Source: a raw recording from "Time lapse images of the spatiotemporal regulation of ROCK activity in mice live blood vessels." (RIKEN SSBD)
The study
Subcutaneous arterioles of living mice were imaged by two-photon microscopy before and after focal laser ablation. Mice expressed FRET biosensors for ROCK, ERK or PKA, or a calcium sensor in smooth muscle; some received drugs or PBS.

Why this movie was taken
It is one ERK-sensor recording in that collection; no drug is listed. Top: grey, total sensor fluorescence (structure, not activity); blue, second-harmonic signal of collagen or striated muscle (channel identities inferred). Bottom: FRET/CFP ratio relative to its baseline median, blue 0.8 through green 1.05 to red 1.3 (higher = more ERK activity), dimmed where signal is weak, grey where a detector saturated (about 22% of raw pixels). One optical plane, 145 x 36 µm, 38 frames, 5.01 s apart, 0 to 188 s. Frames 1-10 are baseline; 11-13 are black, with no images. Ablation is inferred to fall in this pause, at an unrecorded moment; imaging resumes at frame 14 (67 s). Aborted scans were dropped; smoothing was applied, but no motion or focus correction. The sensor is not specific to smooth muscle. Ratios are uncalibrated, can drift or shift several percent with focus, and are unreliable in burned tissue and flowing blood.

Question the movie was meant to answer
Do the vessel's shape and its ERK sensor ratio differ before and after focal laser ablation, and if so where and when?

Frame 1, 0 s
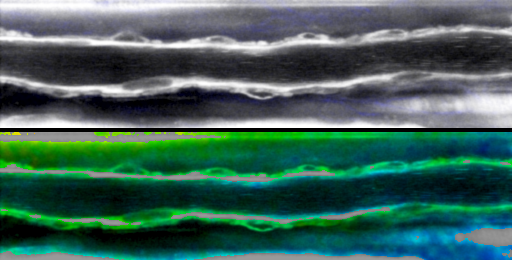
This is a small living arteriole cut lengthwise by the optical plane. Two thin walls enclose a lumen about 10 µm across, where short streaks probably come from moving blood. In arterioles generally, an endothelial lining is wrapped by contractile smooth muscle, whose tone sets diameter and so flow. The sensor is not cell-specific, so I assign cells by shape: the long dim oval bulging into the lumen is probably an endothelial nucleus, and those on the outer face mural or adventitial nuclei, dim perhaps because the sensor is mainly cytoplasmic. The cross-striated tissue beside one wall is probably skeletal muscle.

ERK is a kinase that growth factor receptors, calcium and stress can switch on, in many cells within minutes. Focal ablation will test whether injury raises ERK activity in the wall or neighbouring tissue, and whether the vessel changes calibre.

For now the vessel is uninjured and open, its walls continuous and gently undulating. Readable wall shows a ratio near or slightly below the reference, with no isolated active cell. The brightest wall stretches saturate the detector, so their ERK state is unknown. Ratio differences between surrounding tissues may reflect cell type or optics, so each region is best compared with itself later.

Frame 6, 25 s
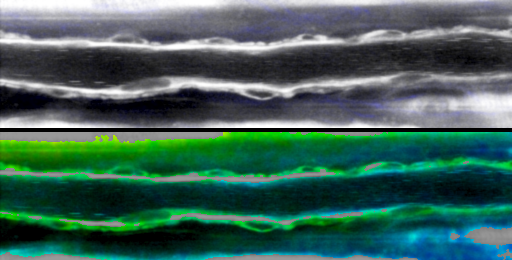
The arteriole is at rest, holding steady tone and still perfused. Its lumen keeps the same width and its walls the same undulations across these 25 s, and the probable endothelial nucleus and the nuclei on the outer face stay in place. Smooth muscle is therefore neither clearly constricting nor relaxing. Many arterioles show vasomotion, slow rhythmic changes in calibre; none stands out here, though a small or fast rhythm could be missed at one image every 5 s.

The short streaks in the lumen fall in new positions in every image and are most numerous at 20 s, which supports blood flow. They are probably sensor-bearing blood cells, perhaps platelets, passing between largely unlabelled red cells.

The ERK ratio in readable wall and surrounding tissue keeps its starting pattern, with only small fluctuations and no spreading or lasting rise. Imaging alone has so far provoked no obvious ERK response, giving a usable baseline, except in the saturated wall.

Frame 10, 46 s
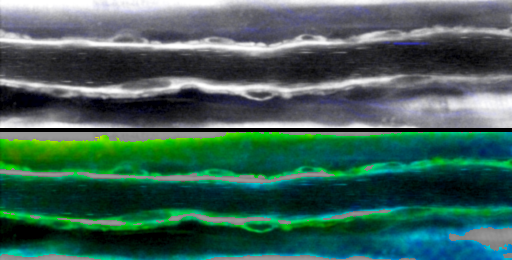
The arteriole is still uninjured, perfused and holding steady tone. Its walls flex slightly from image to image, and the oval mural or adventitial cell on the outer face tilts at 30 s and levels again by 36 s. The lumen shows no lasting change in width, so breathing, pulse or neighbouring muscle is probably nudging the vessel, rather than smooth muscle contracting.

Blood is still flowing, since the luminal streaks are redrawn in every image. From 36 s some also appear in the second-harmonic channel, and because they move they cannot be fixed collagen; autofluorescent blood cells are one guess.

The ERK ratio holds its pattern in readable wall. Tissue outside one wall edges up slightly at one end of the field, but unevenly and next to saturated pixels, so drift or focus could explain it. This is the last image before the pause: later changes should be judged against this open, quiet vessel, allowing for such small fluctuations.

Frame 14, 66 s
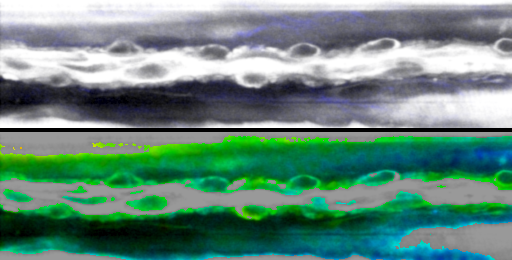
The arteriole has constricted hard across the pause. Both walls have moved inward, the outer width has shrunk by roughly a third (about 15 to 10 µm), and no open lumen remains in this plane. The same nuclei can be followed on both sides. Outer ones now bulge as rounded domes, and the probable endothelial nucleus is shorter and plumper, as expected when contracting muscle squeezes and folds the lining. A plane grazing the wall could also narrow the profile, but would not by itself round the nuclei on both faces.

Luminal streaks are gone, so flow here is probably stopped or greatly reduced. Injury-triggered calcium entry and ROCK signalling in smooth muscle are the likely drivers, though this sensor reports neither. The likeliest injury site is in view: between two outer nuclei, a swollen patch of outer wall saturates the detector and carries a faint second-harmonic signal absent before the pause.

The compacted wall now mostly saturates, hiding its ERK state. Readable wall around the patch, and the outer cell across from it, read about 4–5% higher, while wall farther away is mostly unchanged. This could be an early local response, but it borders burned and saturated tissue and is within what focus can produce, so no clear ERK response accompanies the constriction yet.

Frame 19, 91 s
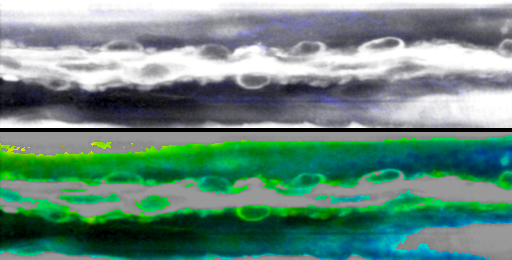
The arteriole is holding most of its constriction. Near the probable injury site the outer width stays close to 10 µm over these 25 s, while the stretch at one end of the field gains roughly 1 µm. No open lumen or moving streaks return, so the smooth muscle is probably keeping most of its force up and flow remains stopped or very low. In smooth muscle generally, Rho kinase can sustain force by inhibiting myosin phosphatase [PMC8339585], but that is not measured here. Narrow dim slits within the packed wall lengthen slightly; they could be folded endothelial nuclei or remnants of the lumen.

One outer cell, half buried in the wall until 81 s, stands out as a complete oval by 86 s, while some nuclei on the opposite face flatten. The vessel may be settling or rolling slightly through the plane, or squeezed cells may still be shifting. The swollen patch of wall across from that cell is shrinking toward a compact spot with second-harmonic signal.

The slight ratio rise around that outer cell fades as it clears the saturated wall, weakening any reading of it as ERK activation. Other readable cells stay near their earlier ratios, so no ERK response is evident within about 25 s of imaging resuming.

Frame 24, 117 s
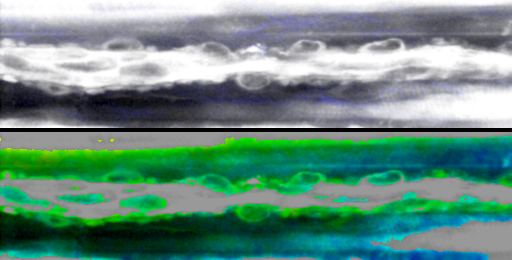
The arteriole still has no open lumen about 50 s after imaging resumed, but its narrowing is no longer uniform. Near the probable injury site the outer width stays close to 10 µm, whereas at one end of the field it has grown from about 11 µm at 66 s to between 13 and 14 µm, most of that since 91 s. Moving streaks do not return, so smooth muscle is probably still sustaining force around the injury rather than giving a brief twitch.

Cells inside the wall are slowly changing profile. One plump oval, probably a nucleus of the lining or inner wall, gradually lengthens along the vessel, which with the local widening could mean the muscle and folded lining are easing away from the injury. However, nuclei on both outer faces lose contrast together, and the large outer cell opposite the injury site loses its crisp rim, so the vessel is also drifting or rolling through the plane. The two cannot be separated here. The swollen patch has thinned to a compact spot, bright in second harmonic, as expected of a laser mark.

The ERK ratio shows no sustained or spreading rise. A small patch of outer wall beside the large outer cell is slightly higher at 97–112 s and fades by 117 s. Readable nuclei stay near their earlier values, so any ERK response must be later, small, or hidden in saturated wall.

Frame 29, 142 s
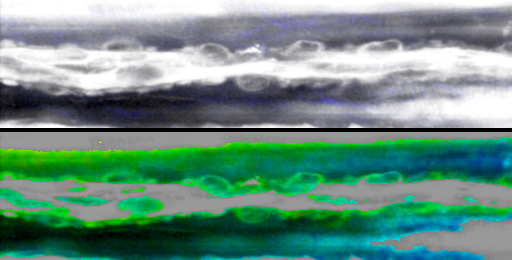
The arteriole stays without an open lumen about 75 s after imaging resumed. Its unevenness persists: the stretch that re-widened levels off near 14 µm, the stretch beside the probable injury site stays close to 10 µm, and beyond it the vessel is only slightly wider. Moving streaks do not return, so smooth muscle is probably still holding force near the injury and flow remains stopped or very low.

The cells keep their places while their profiles change slowly. The plump oval inside the wall loses its sharp edge and lies nearer the outer face by 137–142 s. The outer cell on that same side becomes a shallower dome, and narrow dim slits show more clearly elsewhere in the wall. Because these shifts are gradual and affect many cells, slow rolling or focal drift contributes, though partial relaxation away from the injury remains possible.

The ERK ratio again shows no lasting or spreading rise. A tiny patch of outer wall beside the domed cell is higher at 122 s, then fades, while readable nuclei stay near their earlier values. No ERK response is detectable in readable cells while the narrowing persists; the saturated wall remains unknown.

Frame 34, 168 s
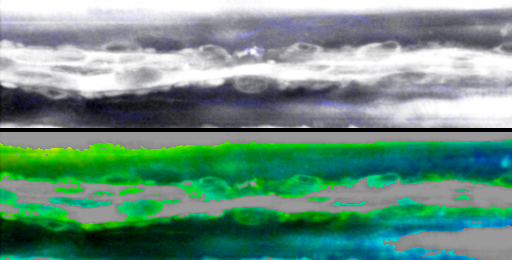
The arteriole still shows no open lumen about 100 s after imaging resumed. The stretch beside the probable injury site stays near 10 µm across, while the re-widened end creeps on to about 14.5 µm, not far below its 16 µm before the pause. No moving streaks return, so flow is probably stopped or very low, and smooth muscle is probably still holding force at least around the injury.

Cells keep their order along the wall while their profiles shift. A small oval on one outer face gains a clear rim by 158–168 s, an outer cell opposite the injury site fades, and the narrow slits in the wall stay closed rather than merging into a lumen. Slow rolling or focal drift explains the fading cells; it may or may not explain all of the local widening. Near the injury, the outer wall around the second-harmonic spot keeps dimming, as if sensor is being lost there.

The tissue outside one wall, probably muscle, rises slightly in ratio at one end from about 152 s. This only brings it back to the level it had when imaging resumed, after a dip around 117 s, and it borders saturated tissue, so drift or optics is likelier than a late ERK response. A small outer-wall patch is higher at 147–152 s, then fades. Readable nuclei show no lasting rise.

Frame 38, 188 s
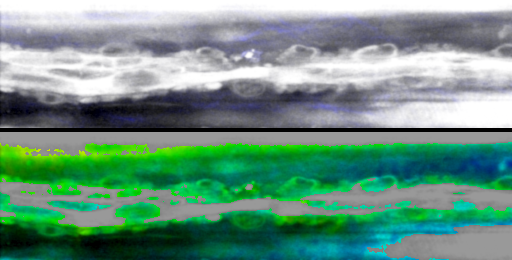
The arteriole ends the recording without an open lumen, about 120 s after imaging resumed, but with its narrowing uneven. Beside the probable injury site it stays near 10 µm across, while the far end of the field has reached about 15 µm, close to its 16 µm before the pause. No moving streaks return, so flow is probably stopped or very low, and smooth muscle is probably still holding force near the injury. By 188 s the dim slits and ovals in the wall are clearer, outer cells change profile and the vessel shifts a little sideways. Motion through the plane contributes, but partial relaxation away from the injury could too. At the injury site, a small bright spot, now strongest in second harmonic, sits where the outer wall has thinned.

The slight ratio rise in tissue outside one wall neither builds nor clearly eases, and other outside tissue on that side rises 1–3% in the last two images, as the whole field shifts; both fit motion better than ERK. The outer-wall patch beside the domed cell is higher at 173–178 s and gone by 188 s, while another patch farther from the injury is higher at 178–188 s. Readable nuclei show no lasting rise.

Vessel shape therefore changed strongly across the pause and stayed changed, most firmly near the injury. ERK showed no clear lasting or spreading response in readable cells within two minutes; the saturated wall, and anything slower, remain untested.

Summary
This is a small living arteriole, in which smooth muscle tone sets calibre and therefore flow. From 0 to 46 s it stayed open, with a lumen about 10 µm across and streaks, probably blood cells, redrawn in every image. ERK ratios in readable cells kept a stable pattern.

By 67 s, after the imaging pause, the walls had converged, the outer width had fallen by roughly a third (about 15 to 10 µm), and lumen and streaks had gone. The same nuclei were recognisable, several now rounded or domed. The likeliest cause is injury-triggered smooth muscle contraction, probably through calcium and ROCK, neither measured here. A plane grazing the wall could also narrow the profile, but the retained, rounded nuclei favour constriction, and a companion recording shows the same convergence followed by reopening.

No lumen reappeared by 188 s. Narrowing held near the probable injury site, but the far end of the field re-widened from about 11 to 15 µm, through partial relaxation, drift through the plane, or both. Flow was probably stopped or low. Small ERK fluctuations came and went without spreading.

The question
Partly answered. Shape differs clearly: the vessel is open in frames 1–10 (0–46 s), and narrowed with no visible lumen along the whole visible length at frame 14 (67 s). The lumen stays closed to frame 38 (188 s), while the outer width stays near 10 µm only beside the injury. Onset falls within the pause, and without a second plane some contribution from focus remains possible.

ERK shows no clear lasting or spreading change in readable nuclei and outer cells through frame 38. Wall next to the injury site reads about 5% higher at 67–77 s, then declines; this borders burned and saturated tissue and is within what focus can produce. Other small rises in outer wall (97–112, 122, 147–152 and 173–188 s) and in outside tissue are no larger than drift or optics could produce. Most of the compacted wall is saturated, so its response is unknown. In mouse epidermis, spontaneous spreading bursts of ERK activity recruit most cells only after about 5 minutes [PMC4337632], so two minutes may be too short. One recording without an unablated control cannot prove cause.

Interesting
1. Between two outer nuclei, a patch of wall is swollen, saturated and faintly second-harmonic-bright at 67 s, then shrinks to a compact bright spot while the wall around it dims. It is probably the laser mark: other recordings in the set show bright marks of this kind in the wall. Confidence is moderate, since collagen or debris could drift in. Recorded laser coordinates, spectral imaging and a death dye would test it.

2. Outer nuclei become domed and a probable endothelial nucleus plumper after narrowing. Contraction may deform nuclei and fold the lining. I am moderately confident that shape changes, less so of cell identity or cause. Cell-specific nuclear labels in fast z-stacks, with and without a ROCK inhibitor, would separate squeezing from focus.

3. Narrowing outlasts the recording near the injury but eases in profile farther away, with luminal streaks absent throughout. A local stimulus that decays with distance could explain it, but so could tilt of the vessel through the plane. I have low to moderate confidence in uneven relaxation and moderate confidence that flow fell. Z-stacks, with plasma dye and line scans upstream and downstream, would show the true calibre, whether flow stops, and whether a clot contributes.

